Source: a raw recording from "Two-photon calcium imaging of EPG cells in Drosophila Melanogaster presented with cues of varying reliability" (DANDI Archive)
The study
The authors ask how the reliability of direction cues shapes the head-direction signal of EPG (compass) neurons in Drosophila, and how cues are combined and learned. Head-fixed flies walk on an air-supported ball with a vertical bright stripe on a 360-degree panorama and/or wind as cues.

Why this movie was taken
It is one of many recordings across flies and cue conditions, not chosen for its content; of three random stretches, it had the most turning. This block is labelled stripe alone, in closed loop (the stripe moves with the fly's own turns). Adult female, 60D05/GCaMP7f; GCaMP7f in EPG neurons brightens with calcium, a proxy for activity. The protocerebral bridge runs across the frame; each half maps all directions. Top: fluorescence, mean of 12 two-photon planes. Bottom: rise above each pixel's 20th percentile in the clip, more smoothed; leftover brain movement also shows. 183 frames, 0 to 59.53 s, about 0.33 s apart, each averaging 3 volumes; motion-corrected in plane, fixed contrast. Scale not recorded; view rotated, possibly mirrored. Ball heading, sampled every 1.5 s, changes mainly at about 3-9, 18-27, 34.5-37.5 and 48-55.5 s, and is nearly constant between.

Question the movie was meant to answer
Where along the bridge is EPG activity over time, and how, if at all, does it relate to the fly's turning?

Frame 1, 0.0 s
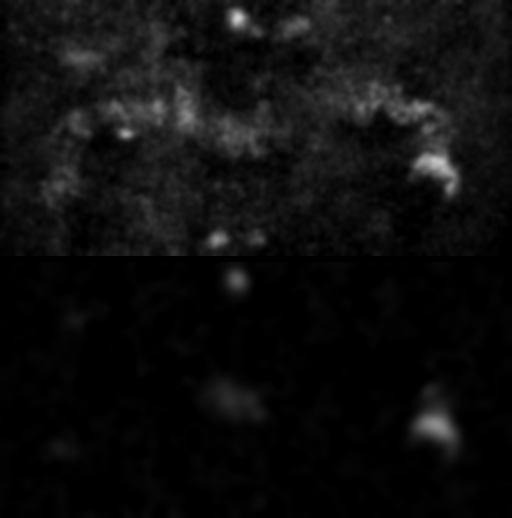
The EPG neurons carry the fly's sense of direction. From other work, each neuron takes input in one wedge of the ellipsoid body, a ring, and sends an axon to one glomerulus of the protocerebral bridge. Local excitation and broad inhibition keep one activity bump on the ring. Because each half of the bridge maps all directions, that bump should appear twice, and as the fly turns, rotation signals and visual input should move both copies the same way along the bridge. Here a stripe that follows the fly's own turns is the programmed cue, so the test is whether the bump travels when the ball heading changes and stays put when it does not.

The network already holds a localized state. GCaMP7f is brightest in the outermost glomeruli of one half, and its rise above baseline is strongest there, with a weaker, broader rise in the innermost glomeruli of the opposite half, beside the midline. That spacing suits two copies of one bump, although their strengths differ, perhaps from uneven expression or imaging depth. The rest of the arch shows mostly resting fluorescence. Compact spots outside it are probably cell bodies or neurites; one also stands above its baseline, so it may be active or slightly displaced. One frame cannot show which heading the bump represents.

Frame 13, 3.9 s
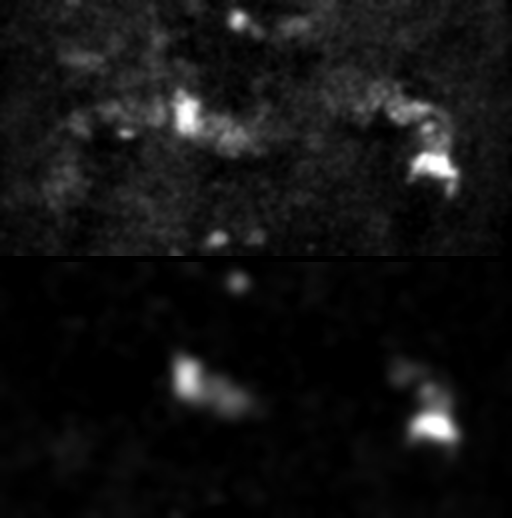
The EPG bump edges along the bridge before the fly turns, then strengthens as the turn begins. At first it weakens slightly, with the outermost glomeruli dimming until about 1.6 s. In the opposite half, the glomerulus just lateral to the initial broad patch then brightens from about 2 s and becomes that half's peak. By 3.3 s the other copy has spread from the outermost glomeruli toward the midline. Both changes go the same way along the bridge, as expected if one ring bump is shifting, but the outermost peak stays put and surges at 3.6-3.9 s, so this is a partial shift plus broadening.

The shift starts about a second before the recorded turn: heading is still 0 at 3.0 s and -90 degrees at 4.5 s. It also runs against the direction in which negative turns move the bump in this fly's stripe-and-wind recording. The turn therefore does not readily explain it; drift of a weak bump, or recovery of one copy before the other, fits better. The later surge in both halves coincides with turn onset, and in other work EPG bump intensity rises with rotational speed [PMC5440168, PMC9729112].

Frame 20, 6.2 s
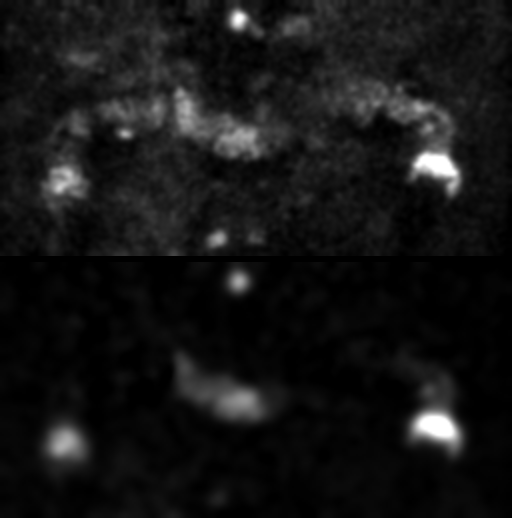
The EPG bump first continues its earlier shift, then turns back toward the seam, but it covers far less angle than the fly turns. Until 4.6 s, calcium grows in the off-midline peak of one half and in the arm reaching toward the midline in the other, both in the original direction. By 5.2 s the off-midline peak has dropped. That half's outermost glomeruli, nearly silent before, light up and stay lit. After a near-pause, by 6.2 s its innermost glomeruli overtake the fading peak, and the opposite arm fades back toward its outermost end.

The two ends of a half map to neighbouring ring wedges, so activity at both fits one bump straddling that seam, not a second bump. Coordinated change in both halves also argues against brain movement alone.

Heading goes from -90 degrees at 4.5 s to -292 at 6.0 s, about 135 degrees per second. The backward shift matches negative turns in this fly's stripe-and-wind recording, yet it spans only about one glomerulus, roughly 45 degrees. A fast turn was probably under-integrated, or the stripe had little hold on the bump. The brightest outermost glomeruli never release, so the bump is broad while it moves.

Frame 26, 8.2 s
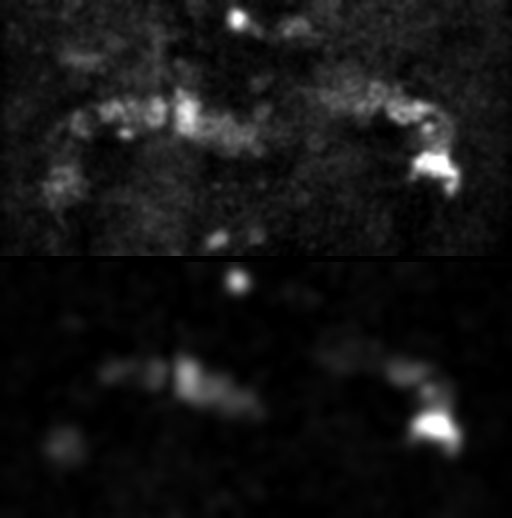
The EPG bump finishes its return, sits at the seam while heading is nearly steady, then sets off again in its original direction. By 6.5 s the off-midline peak has gone, leaving compact calcium in the innermost glomeruli of one half and at both outer ends. This holds until about 7.2 s, so local excitation and broad inhibition are probably keeping the bump narrow.

At 7.5 s weak activity appears midway along both arms, ahead of the main bump. By 7.9 s the intervening glomeruli join in, and by 8.2 s the off-midline glomerulus is again that half's peak, while the innermost and outermost glomeruli of that half fade together. Their joint fading supports one bump leaving the seam. In the other half, the arm just inside the bright outer end rises, a matching shift.

Heading barely changes from 6.0 to 7.5 s (-292 to -287 degrees), then the turn reverses, reaching -255 by 9.0 s. The bump therefore waits and then goes the opposite way, matching the change in turn direction, although its shift of about one glomerulus or more exceeds that small turn. The early distant rise suggests brief broadening, not a purely smooth slide. The brightest outer end still does not release.

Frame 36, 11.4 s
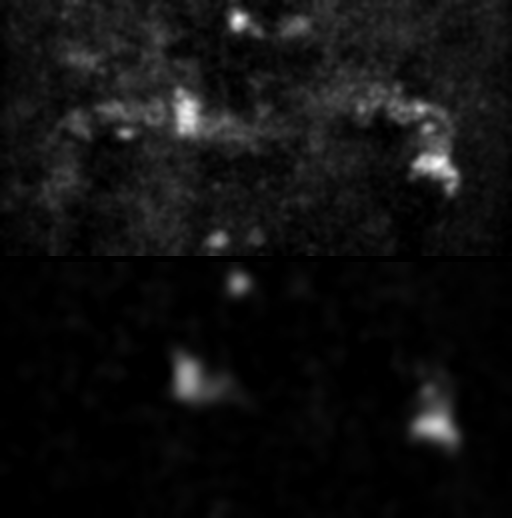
The EPG bump completes its shift away from the seam, narrows, then holds the same place at lower amplitude as turning stops. By 9.2 s the innermost and outermost glomeruli of one half have fallen nearly silent, and calcium concentrates in the off-midline glomerulus, strongest around 9.2-9.8 s. The other half matches: its outer end dims while the arm just inside it is active until 9.8 s, so that end does partly release.

At 10.5 s the off-midline peak drops, its medial neighbour gains relative weight, and the opposite arm fades, leaving mainly the outer end. The bump's centre changes by only about 5 degrees over this, a small fraction of a glomerulus, so this is loss of amplitude with little or no real movement.

Heading is constant within about 3 degrees after 9 s, so a persistent bump fits a stored direction, probably held by recurrent excitation and the now steady stripe. The weakening may reflect reduced movement-related drive, since bump intensity follows rotational speed in other work [PMC5440168], but walking is not shown.

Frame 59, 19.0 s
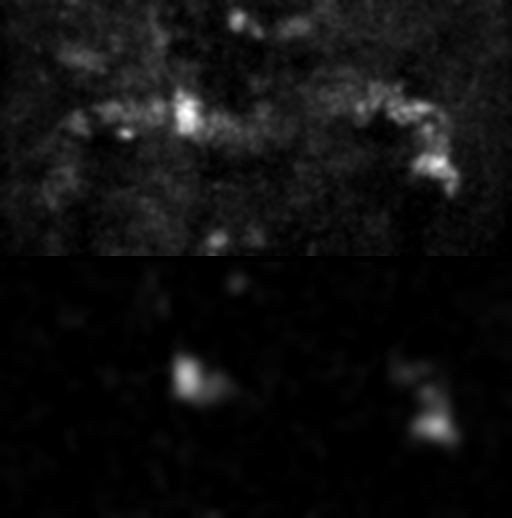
The EPG network keeps its direction while the bump fades, then re-strengthens it in nearly the same place before the fly turns. From 11.4 to 16.4 s, calcium declines gradually in both copies, leaving the off-midline glomerulus barely above baseline, about level with its medial neighbour, while the opposite outer end stays dimly active. No new peak appears. Heading stays within 1-2 degrees, so stored direction and bump amplitude are changing separately here: probably the fly moves less and excitatory drive falls, while the steady stripe and recurrent connections hold position.

The off-midline glomerulus begins to recover at 16.7-17.3 s and is strong by 19.0 s. The opposite arm also rises from the outer end toward the midline, which suggests broadening or a slight shift in the original direction. Heading is unchanged through 18.0 s and has moved only 8 degrees by 19.5 s, so the recovery starts before any recorded turn. Forward walking, preparation to move or arousal could restore the drive; turning alone cannot. The compact spot outside the arch dims without recovering by 19.0 s, so it does not follow the bump moment by moment.

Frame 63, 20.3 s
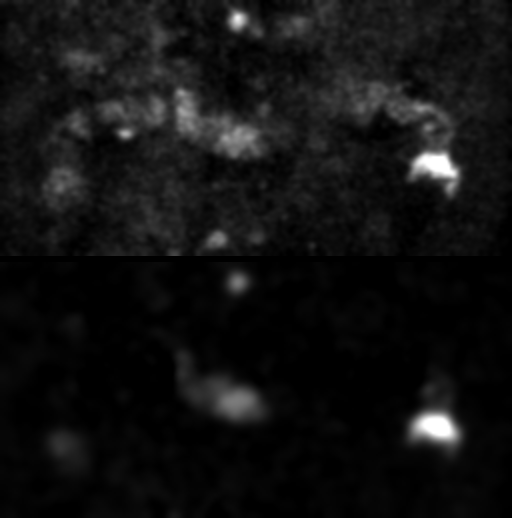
The EPG bump strengthens in place, then swings quickly back to the seam as the fly turns. Until 19.6 s the off-midline glomerulus intensifies and the opposite arm rises toward the midline, extending the earlier recovery. The direction then reverses. At 20.0 s calcium stretches from the off-midline peak into the innermost glomeruli, which dominate by 20.3 s, while that half's outermost glomeruli begin to light up. The opposite arm fades as its outer end surges, so both copies move the same way, by about one glomerulus, within about 0.7 s.

Heading goes from -266 degrees at 19.5 s to -303 at 21.0 s. This is another negative turn, and the bump moves back toward the seam as it did in the first one. Rotation signals and the moving stripe probably drive the shift together. Unequal rises suggest either stronger drive or uneven reporting across glomeruli. The calcium indicator's slow decay could explain the leftover off-midline signal.

The compact spot outside the arch now brightens as the opposite outer end surges; it may be an EPG cell body or neurite serving that outer glomerulus.

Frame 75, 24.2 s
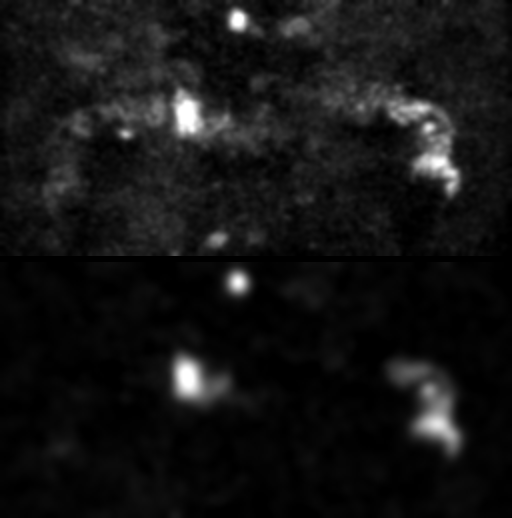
The EPG bump stays at the seam for about 2 s while the fly pauses, then moves back in its original direction as the turn reverses. By 20.6-20.9 s the leftover off-midline signal has gone, as expected if it was slowly decaying calcium. The innermost and outermost glomeruli of that half stay active together, strongest around 22.2 s, again fitting one bump across the seam.

By 22.9 s activity spreads laterally from the innermost glomeruli as the outermost ones dim. At 23.6 s the bump spans the intervening glomeruli, and by 24.2 s the off-midline glomerulus dominates. The opposite copy extends along its arm as its outer end weakens, clearly releasing in part.

Heading is nearly constant from 21.0 to 22.5 s (-303 to -307 degrees), then turns positive to -212 by 24.0 s. The hold therefore fits a pause, and the departure fits the reversed turn, with rotation signals and the stripe probably acting together. The bump moves about 55 degrees for about 95 degrees of turning, so it undershoots.

The compact spot outside the arch keeps brightening until about 24 s, after the bump has begun to leave, as a slow or delayed calcium response would.

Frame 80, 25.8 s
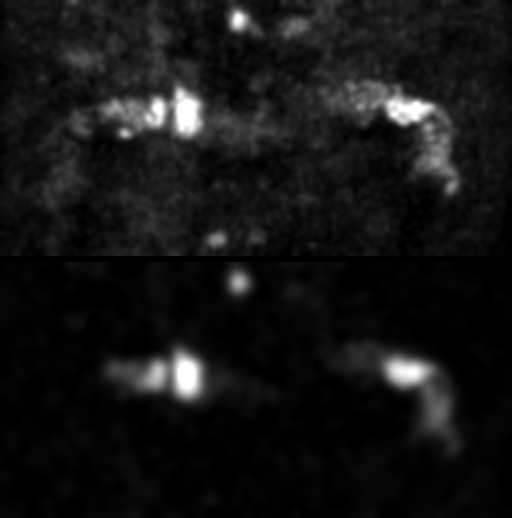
The EPG bump pauses although the fly is turning, then moves further in its original direction, with its copy in the half that was long dominated by the outer end now clearly leaving that end. Until 25.2 s the off-midline glomerulus and its weaker medial neighbour barely change, while the opposite outer end steadily loses calcium. From 25.5 s the part of that arm nearer the midline brightens, and by 25.8 s it is that half's peak, with weak activity spreading further medially. In the other half, glomeruli lateral to the off-midline one light up as its medial neighbour starts to fade.

Heading goes steadily positive, from -212 degrees at 24.0 s to -141 at 25.5 s, the sign expected for this shift. The bump lags and then catches up, gaining about 30 degrees in 0.6 s, while the sampled turning rate does not increase. The off-midline glomerulus stays bright, so the bump is broad or its calcium is decaying slowly (display saturation could hide a decline).

The compact spot outside the arch dims by 24.9 s, after the opposite outer end began to lose calcium, which fits a delayed follower of that end.

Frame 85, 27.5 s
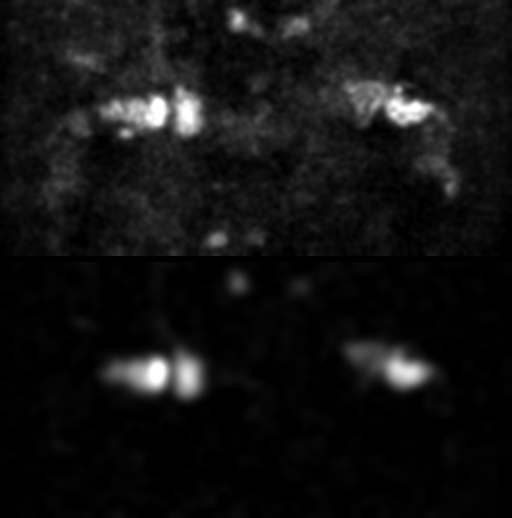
The EPG bump completes its step in the original direction and settles about one glomerulus further along as the turn ends. In one half, the glomerulus just lateral to the off-midline one brightens quickly by 26.2 s and is that half's peak by about 27 s, while the off-midline glomerulus declines steadily. In the other half, the outer end and the bend of the arm fade to near baseline by 27.1 s. There the peak holds its place and activity just medial to it firms up, so both copies shift the same way.

The old glomeruli's slow loss, against the new ones' quick rise, suggests that much of the earlier breadth was decaying calcium, with inhibition probably silencing neurons the bump had left. The outer end has now clearly released, so its earlier persistence was not fixed background fluorescence.

Heading becomes nearly constant around 27 s, and the peaks change little in position after that, as expected if rotation drive has ceased. The compact spot outside the arch keeps dimming, again compatible with delayed tuning to the seam heading.

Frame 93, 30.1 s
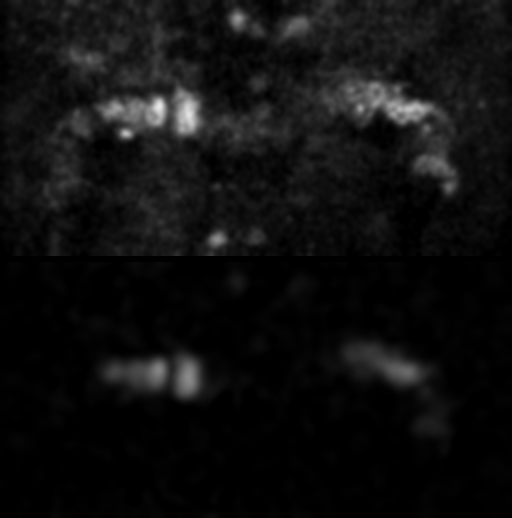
The EPG bump fades roughly in place once turning has stopped, keeping its direction while losing amplitude, as it did after the first turn. From 27.5 to 29.8 s the peak glomerulus of one half dims steadily and the opposite peak weakens too, yet neither copy moves to a new site. With heading nearly constant, the steady stripe and recurrent excitation probably hold the position while movement-related drive falls, though walking is not shown.

The profile also flattens. The old off-midline glomerulus falls until about 28.5 s, then levels off and edges up, matching or slightly exceeding its lateral neighbour by 30.1 s. In the other half, the outer end faintly reappears from 29.8 s, which suggests a slight slip back toward the seam. However, activity medial to that half's peak persists, so weaker inhibition and broadening fit as well. Renewed off-midline calcium cannot be slow indicator decay alone. The compact spot outside the arch continues to dim.

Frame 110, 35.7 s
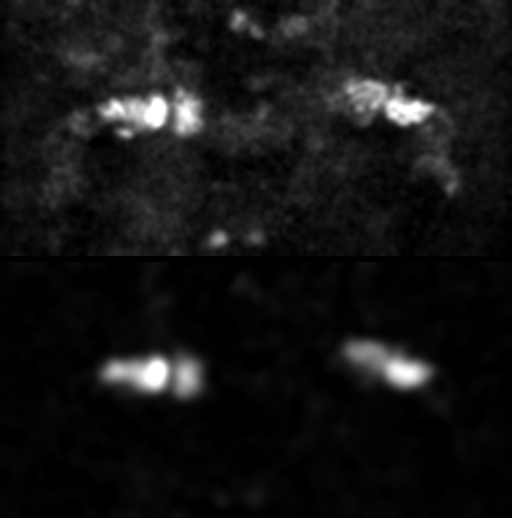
The EPG network lets its bump sink to a weak, flattened state while heading is constant, then rebuilds it abruptly before the main part of the next turn. From 30.1 to 34.7 s both copies lose calcium. The off-midline glomerulus outweighs its lateral neighbour until about 34.3 s, while a faint rise persists at the opposite outer end. The bump's centre slips by about half a glomerulus toward the seam with heading fixed within a degree, though flattening could contribute; a weakly driven bump probably drifts more easily, even with the stripe steady.

Between 34.7 and 35.7 s activity surges in both halves. The lateral neighbour becomes the clear peak, the opposite arm brightens strongly, and that half's outer end dims. The bump therefore returns roughly to where the previous turn left it, with inhibition probably suppressing the outer end.

Heading changes by only 5 degrees between 34.5 and 36.0 s, so a recorded turn cannot account for a surge this large or for the roughly 40 degree return. Forward walking, preparation to turn or arousal probably supplies the excitation, and stronger drive may let the attractor sharpen and recentre.

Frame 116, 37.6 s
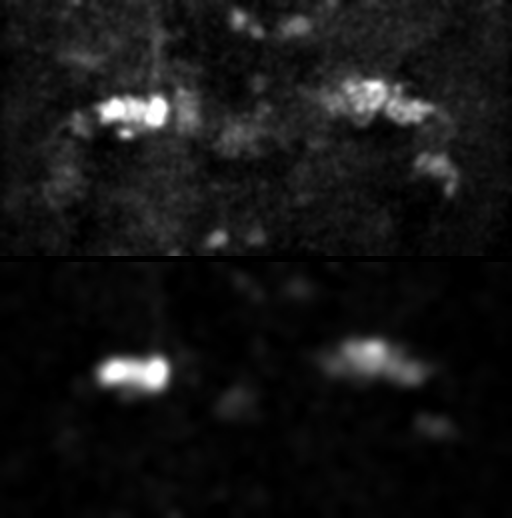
The EPG bump swings briefly back toward the seam, then reverses and moves to its farthest position yet in the original direction as the fly turns. From 35.7 to about 36.5 s the off-midline glomerulus brightens to match or exceed its lateral neighbour, while activity spreads from the opposite arm into its bend. From 37.0 s both changes undo: the off-midline glomerulus falls close to baseline by 37.6 s, the glomerulus two places lateral to it brightens, and the opposite peak passes to the glomerulus nearer the midline. Heading goes from -77 degrees at 36.0 s to +2 at 37.5 s, a positive turn like the one that moved the bump this way at 22.5-27 s, so rotation signals and the stripe probably drive the advance. No recorded reversal matches the short backward swing, though one shorter than the 1.5 s sampling could be missed.

By 37.6 s calcium also rises weakly in the innermost glomeruli of one half and at the opposite outer end, earlier paired at the seam. Their matching suggests seam-tuned neurons are weakly excited or briefly released from inhibition, as a possible faint second bump. Leftover decay is unlikely, because these sites are rising. Heading is back near 0, where the bump sat at the seam at the start, so the returning stripe may be exciting them.

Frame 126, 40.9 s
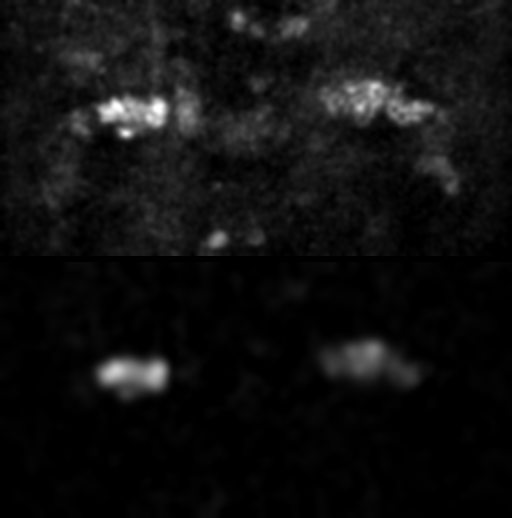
The EPG bump holds its place and loses amplitude once turning stops, the third time this movie shows direction persisting while activity falls. The same pair of neighbouring glomeruli stays active in one half from 37.6 to 40.9 s, and the opposite arm keeps its peak, while both copies dim. With heading nearly constant, recurrent excitation and the steady stripe probably hold the position as movement-related drive declines, though walking is not shown.

The faint seam activity disappears first: the innermost glomeruli of one half and the opposite outer end fade together and are near baseline by 39.3 s, while the main bump remains strong. Their joint loss supports a brief, weak second bump, probably silenced by broad inhibition or by falling drive, with indicator decay setting the pace.

Within the surviving bump, the lateral glomerulus of the pair goes from slightly weaker than its partner to equal or brighter, and the opposite arm's medial edge fades less than its peak. This could be slight drift in the original direction, or just flattening.

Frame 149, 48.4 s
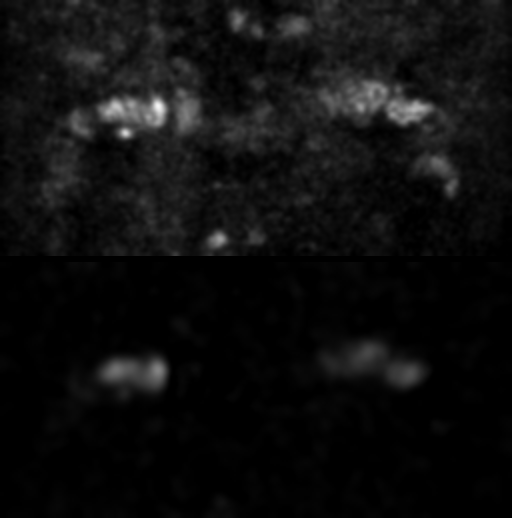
The EPG bump keeps its general direction and continues to lose amplitude while heading is constant, but it slips briefly back toward the seam. From about 41.2 s until about 44.5 s the off-midline glomerulus, silent before, rises weakly, and the more medial of the two bright glomeruli becomes the stronger. In the opposite half the arm's medial edge fades by 44.5 s, a matched shift. The bump's centre moves by only about 10-15 degrees. The off-midline glomerulus is back near baseline by about 46 s and that medial edge partly returns, so the slip largely undoes itself. This weakens my suggestion of drift in the original direction.

A larger slip occurred at 30-34 s, so a weakly driven bump probably wanders more, with recurrent excitation and perhaps the steady stripe limiting it. Heading stays at 1 degree on every sample, which leaves little room for unlisted turns as the cause.

By 48.4 s the glomerulus nearer the bend of the opposite arm rises to rival that half's peak. The other half shows no comparable shift, so movement of the whole bump is not established.

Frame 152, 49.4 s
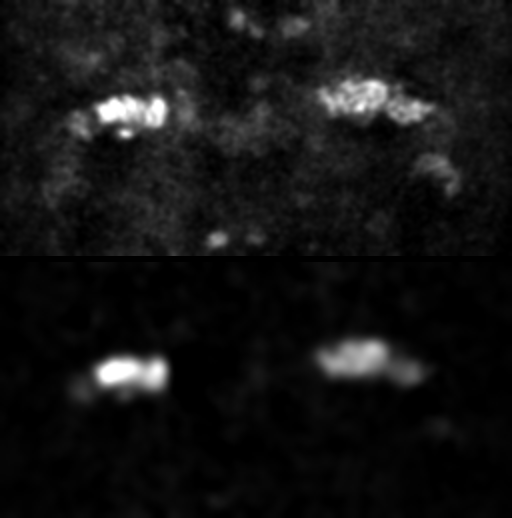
The EPG network rebuilds its bump as the fly starts turning again and moves it in the original direction, this time in both halves. Little changes until 48.7 s, but by 49.1 s calcium is climbing in both copies. In one half, the lateral glomerulus of the bright pair overtakes its medial partner and leads by 49.4 s. Its next lateral neighbour begins to rise weakly, and the off-midline glomerulus dims. In the opposite half, the part of the arm nearer the midline surges while the glomerulus by the bend rises little. The bend glomerulus's rise at 48.4 s was therefore brief and did not mark the start of this turn's shift.

Heading goes from 1 degree at 48.0 s to 63 at 49.5 s, a positive turn, and the bump shifts the way earlier positive turns took it, by about 20 degrees. Unlike the surge at 34.7 s, which came with almost no turning, this one coincides with the turn, so rotation signals, the moving stripe and movement-related gain could all contribute. Both old sites remain active, so this is still a partial shift with strengthening. Brain movement alone would not reweight both halves so consistently.

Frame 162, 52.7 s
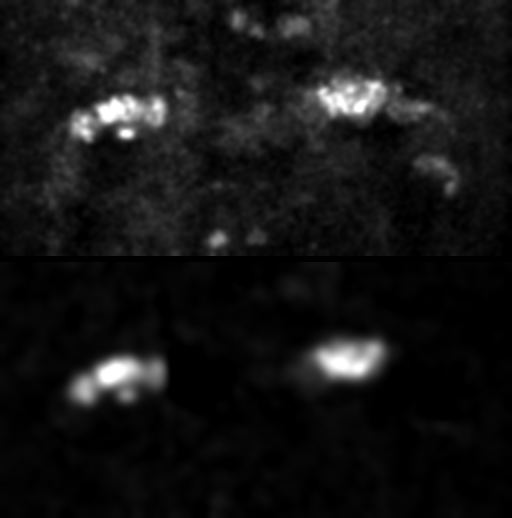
The EPG bump slips slightly back when the fly reverses, then steps to its farthest position yet as the turn resumes. At 49.7-50.0 s the bright pair holds in one half while their lateral neighbour rises a little, and the opposite arm's medial part joins in. Both of these leading edges then fade together until 51.4 s, so the bump moves back by about 15 degrees, and they recover by 51.7-52.0 s. Between 52.0 and 52.7 s the lateral neighbour lights up as the pair's medial member dims, and the opposite arm's medial part becomes that half's peak, with faint activity spreading toward the midline.

Heading explains the order: it falls from 63 degrees at 49.5 s to 23 at 51.0 s, then climbs to 112 at 52.5 s. The bump follows both signs but covers well under half of each turn by the time heading has been reached. Rotation signals and the moving stripe probably drive the step, with inhibition silencing the trailing neurons.

The innermost glomeruli and opposite outer end rise faintly together at 50.7-51.7 s, about as strongly as at 37.6 s. This is a second sign of weak activity at the seam beside a strong main bump, again when heading is near its starting value.

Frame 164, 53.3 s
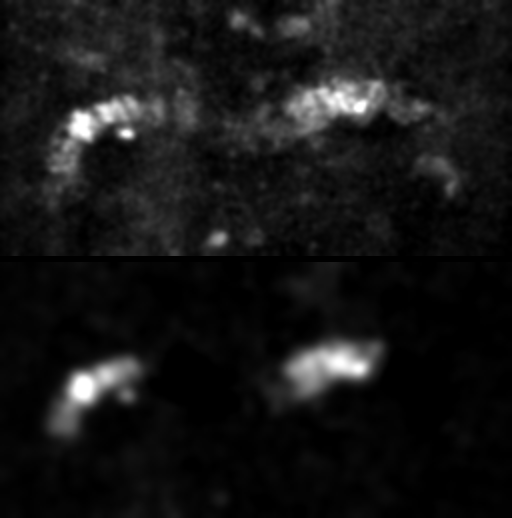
The EPG bump now moves fast in its original direction, reaching a new farthest position in both halves. In the half where the bump has been moving laterally, the peak passes to the next lateral glomerulus by 53.0 s. The medial member of the old pair is nearly silent by 53.3 s, the former peak is fading, and the glomerulus beyond the new peak is rising. In the other half, calcium spreads toward the midline from 53.0 s as the lateral edge weakens, though the old peak there is still strongest.

The bump covers about 55 degrees, a little over one glomerulus, in 0.6 s. Heading climbs from 112 degrees at 52.5 s to 232 at 54.0 s, about 80 degrees per second on average. Sign and speed therefore both fit, and for this short stretch the bump keeps pace with the fly, with rotation signals and the moving stripe probably pushing together. Neurons ahead are recruited before those behind fall silent, so slow calcium decay may exaggerate the breadth.

Activity is now approaching that half's outermost glomeruli, so the bump is nearing the seam from the side opposite its earlier position.

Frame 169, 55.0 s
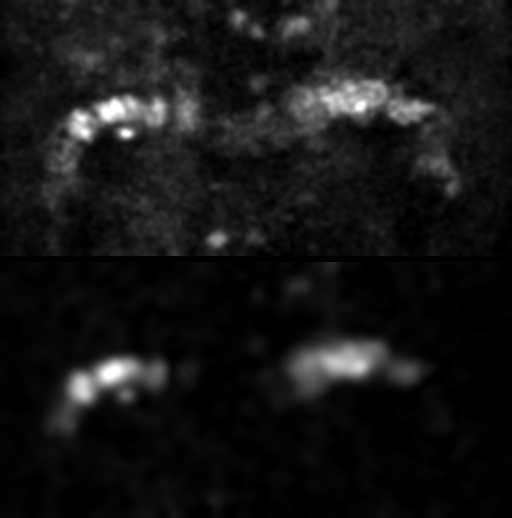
The EPG bump stops short of the seam, holds briefly, then swings back although no turn back is recorded. Until 54.0 s the new peak glomerulus stays dominant in one half. Its lateral neighbour rises slightly at 53.6 s, but activity never takes over the outermost end, so the approach at 53.3 s did not become a crossing.

From 54.3 s the former peak, one glomerulus medial, re-brightens, nearly matches the leader at 54.6 s and overtakes it by 55.0 s, when the medial member of the old pair lights up again and the lateral glomeruli dim. In the opposite half, calcium nearest the midline falls and the bend glomerulus lights up from about 54.3 s, a matched reversal.

Silenced neurons regaining calcium means they were re-excited, not slowly decaying. Heading is 232 degrees at 54.0 s and 245 at 55.5 s, so the fly is, if anything, still turning slowly the same way. The bump moves about 35 degrees the other way by 55.0 s. An overshoot being corrected by the network, or by the stripe, is a better guess than a turn back, although a brief reversal between samples cannot be excluded.

